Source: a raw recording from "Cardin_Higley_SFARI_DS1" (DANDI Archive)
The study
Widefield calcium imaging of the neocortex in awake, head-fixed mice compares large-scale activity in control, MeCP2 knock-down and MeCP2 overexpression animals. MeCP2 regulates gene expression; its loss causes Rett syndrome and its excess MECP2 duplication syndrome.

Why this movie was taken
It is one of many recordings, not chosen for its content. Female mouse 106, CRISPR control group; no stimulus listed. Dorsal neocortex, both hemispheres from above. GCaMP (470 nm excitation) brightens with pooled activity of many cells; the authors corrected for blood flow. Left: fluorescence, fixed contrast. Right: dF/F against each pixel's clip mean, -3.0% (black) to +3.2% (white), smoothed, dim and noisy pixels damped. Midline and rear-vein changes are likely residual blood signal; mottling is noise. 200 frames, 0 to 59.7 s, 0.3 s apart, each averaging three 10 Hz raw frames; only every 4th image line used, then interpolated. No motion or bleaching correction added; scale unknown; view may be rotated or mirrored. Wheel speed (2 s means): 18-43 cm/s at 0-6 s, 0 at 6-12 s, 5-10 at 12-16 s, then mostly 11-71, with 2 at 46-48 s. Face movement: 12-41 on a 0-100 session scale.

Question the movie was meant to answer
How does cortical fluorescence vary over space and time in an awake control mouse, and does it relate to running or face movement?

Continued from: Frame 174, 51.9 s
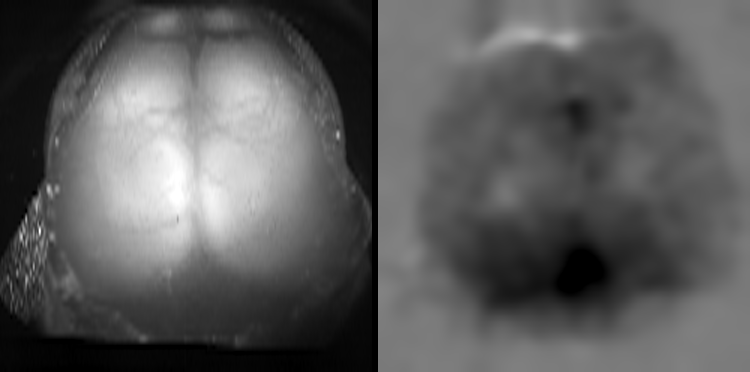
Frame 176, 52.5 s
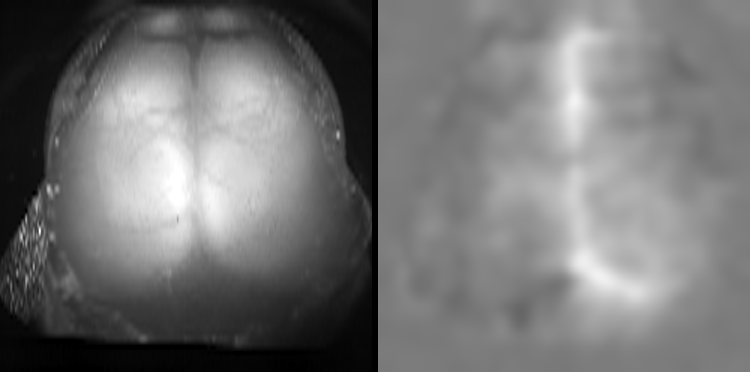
The venous system reverses again, and the cortex returns to slightly above average without a strong burst. By 52.2 s most of both hemispheres has recovered, with paired central patches, probably limb sensorimotor cortex, mildly raised. These patches were also relatively spared at 51.9 s, so modest firing during running is plausible. Posterior cortex lags slightly, then its deep loss is gone by 52.5 s, which further favours blood over silenced visual neurons.

The sinuses change from front to back: the anterior midline turns positive at 52.2 s while the rear confluence and one probable transverse sinus are still dark. By 52.5 s nearly the whole sagittal sinus is bright, continuing into the opposite transverse sinus, while the first keeps a faint deficit. Less light-absorbing blood in these veins, draining unequally on the two sides, could explain this, and a sideways brain shift large enough to do so is not visible.

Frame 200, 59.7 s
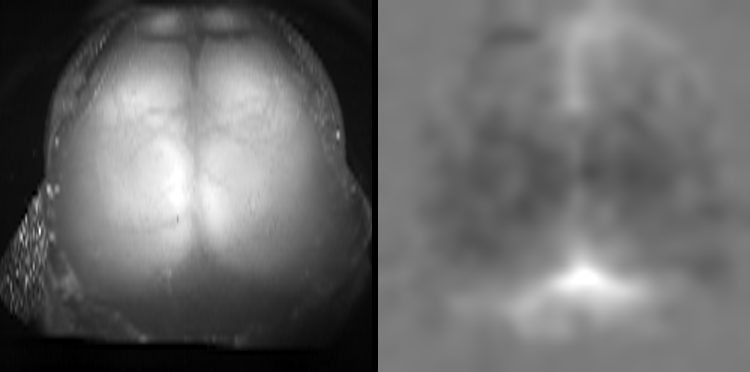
The cortex ends the clip alternating between shallow troughs and returns to near average, with no strong burst, although the wheel averages indicate steady running at 45 to 58 cm/s. It is mildly raised at 52.8 to 53.1 s, by about 1% in central and posterior cortex, then both hemispheres dim at 54.3 to 54.9 s, mainly in lateral, central and posterior areas. One hemisphere is darker at 57.3 s, and matched central patches, probably limb and trunk sensorimotor cortex, are low at 59.7 s. Pooled firing may be waning with arousal, or cortical blood inflow may be incompletely corrected. These central dips reach only about 0.7% and last a second or less, against losses of 1.5 to 2.5% in the first rest and the near stop, so the idea that these patches lose motor drive on stopping still stands.

The rear confluence stays positive from 52.5 s, through troughs and recoveries alike, so venous darkening cannot explain the troughs. Both probable transverse sinuses are bright by 56.1 s, so the inequality at 52.5 s was temporary. Its steady signal fits the steady running, with less light-absorbing blood in the sinuses. Overall, the sinuses follow running speed more closely than the cortex does. Averaged face movement stays at 22 to 33 and does not track these dips clearly.

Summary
The mouse's dorsal cortex reports pooled calcium entry during firing through GCaMP, so each patch sums many cell bodies and neuropil. Activity comes as brief bursts and troughs, usually shared by both hemispheres. Bursts at 13.8, 21.9 and 38.7 to 39.0 s are strongest in central cortex, probably limb and trunk sensorimotor areas. A longer posterior rise, from 16.2 to 19.8 s with a peak near 3% at 17.1 to 17.4 s, merges with a venous signal. Central cortex stays about 1.5% low through the first rest, from 5.4 to 13.2 s, while lateral cortex stays near average. Shorter troughs occur at 28.2, 31.2 to 31.5, 34.8, 40.8 and 45.0 s, and the deepest, at 47.1 to 47.4 s, falls in a near stop and rebounds at 48.0 s. Shallow troughs continue to 59.7 s. Motor drive, sensory feedback and arousal are plausible drivers. The sagittal sinus and rear confluence swing most, negative when the mouse rests or slows and positive in fast running, probably through venous filling.

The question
Fluorescence clearly varies over space and time: central and posterior cortex rise and fall within 0.3 to 2 s, mostly on both sides, though the hemispheres diverge at 28.8 to 29.4 and 42.6 s. Its relation to running depends on place. In 2 s means, wheel speed correlates strongly with the rear confluence and anterior midline (r about 0.85), moderately with frontal (0.64) and central cortex (0.5), and not with lateral cortex. The central link rests mainly on the first rest and the near stop; after 16 s it is only about 0.24, and cortex falls at 27 to 28 s within the fastest running. The frontal link may share the venous signal. Another recording of this mouse supports a running response: slow walking after long rest raised central cortex by about 2.5 to 6%, roughly twice the lateral change, though the sinuses rose too. Face movement correlates weakly with central cortex (0.4), and not at all once the first 12 s are left out. The 2 s averages cannot set the order of events, and one animal cannot establish a general rule.

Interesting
1. The sinuses follow running speed better than the cortex does. In other mice, large draining veins lose haemoglobin at running onset (PMC11931294) and most dural vessels constrict while running (PMC4181491), which fits the bright sinuses here. I am fairly confident that this is not firing. The image shifts by less than about 0.1% of its width at the large reversals examined, too little to explain them, although movement out of focus is not excluded. Compare reflectance images and GFP control mice at running starts and stops.

2. Central cortex is low in both slow periods, and its losses there are two to three times deeper than most dips during running. Sinuses as dark at 15.6 and 21.0 to 21.6 s come with near-average central cortex, which favours lost limb motor drive over blood. Confidence is moderate, with only two such periods. Align many stops in the 10 Hz data.

3. Central cortex leads and posterior cortex outlasts it at 13.8 to 14.4 and 39.0 to 39.3 s, but not clearly at 21.9 to 22.8 s, when the centre stays highest. Confidence is low. Measure regional lags over many bursts against paw and face video.

4. Broad troughs during running at 28.2 and 54.3 to 54.9 s occur without rear-confluence darkening. They could mark lapses in arousal or lagging cortical blood inflow. Compare pupil size, electrical recordings and reflectance during troughs.

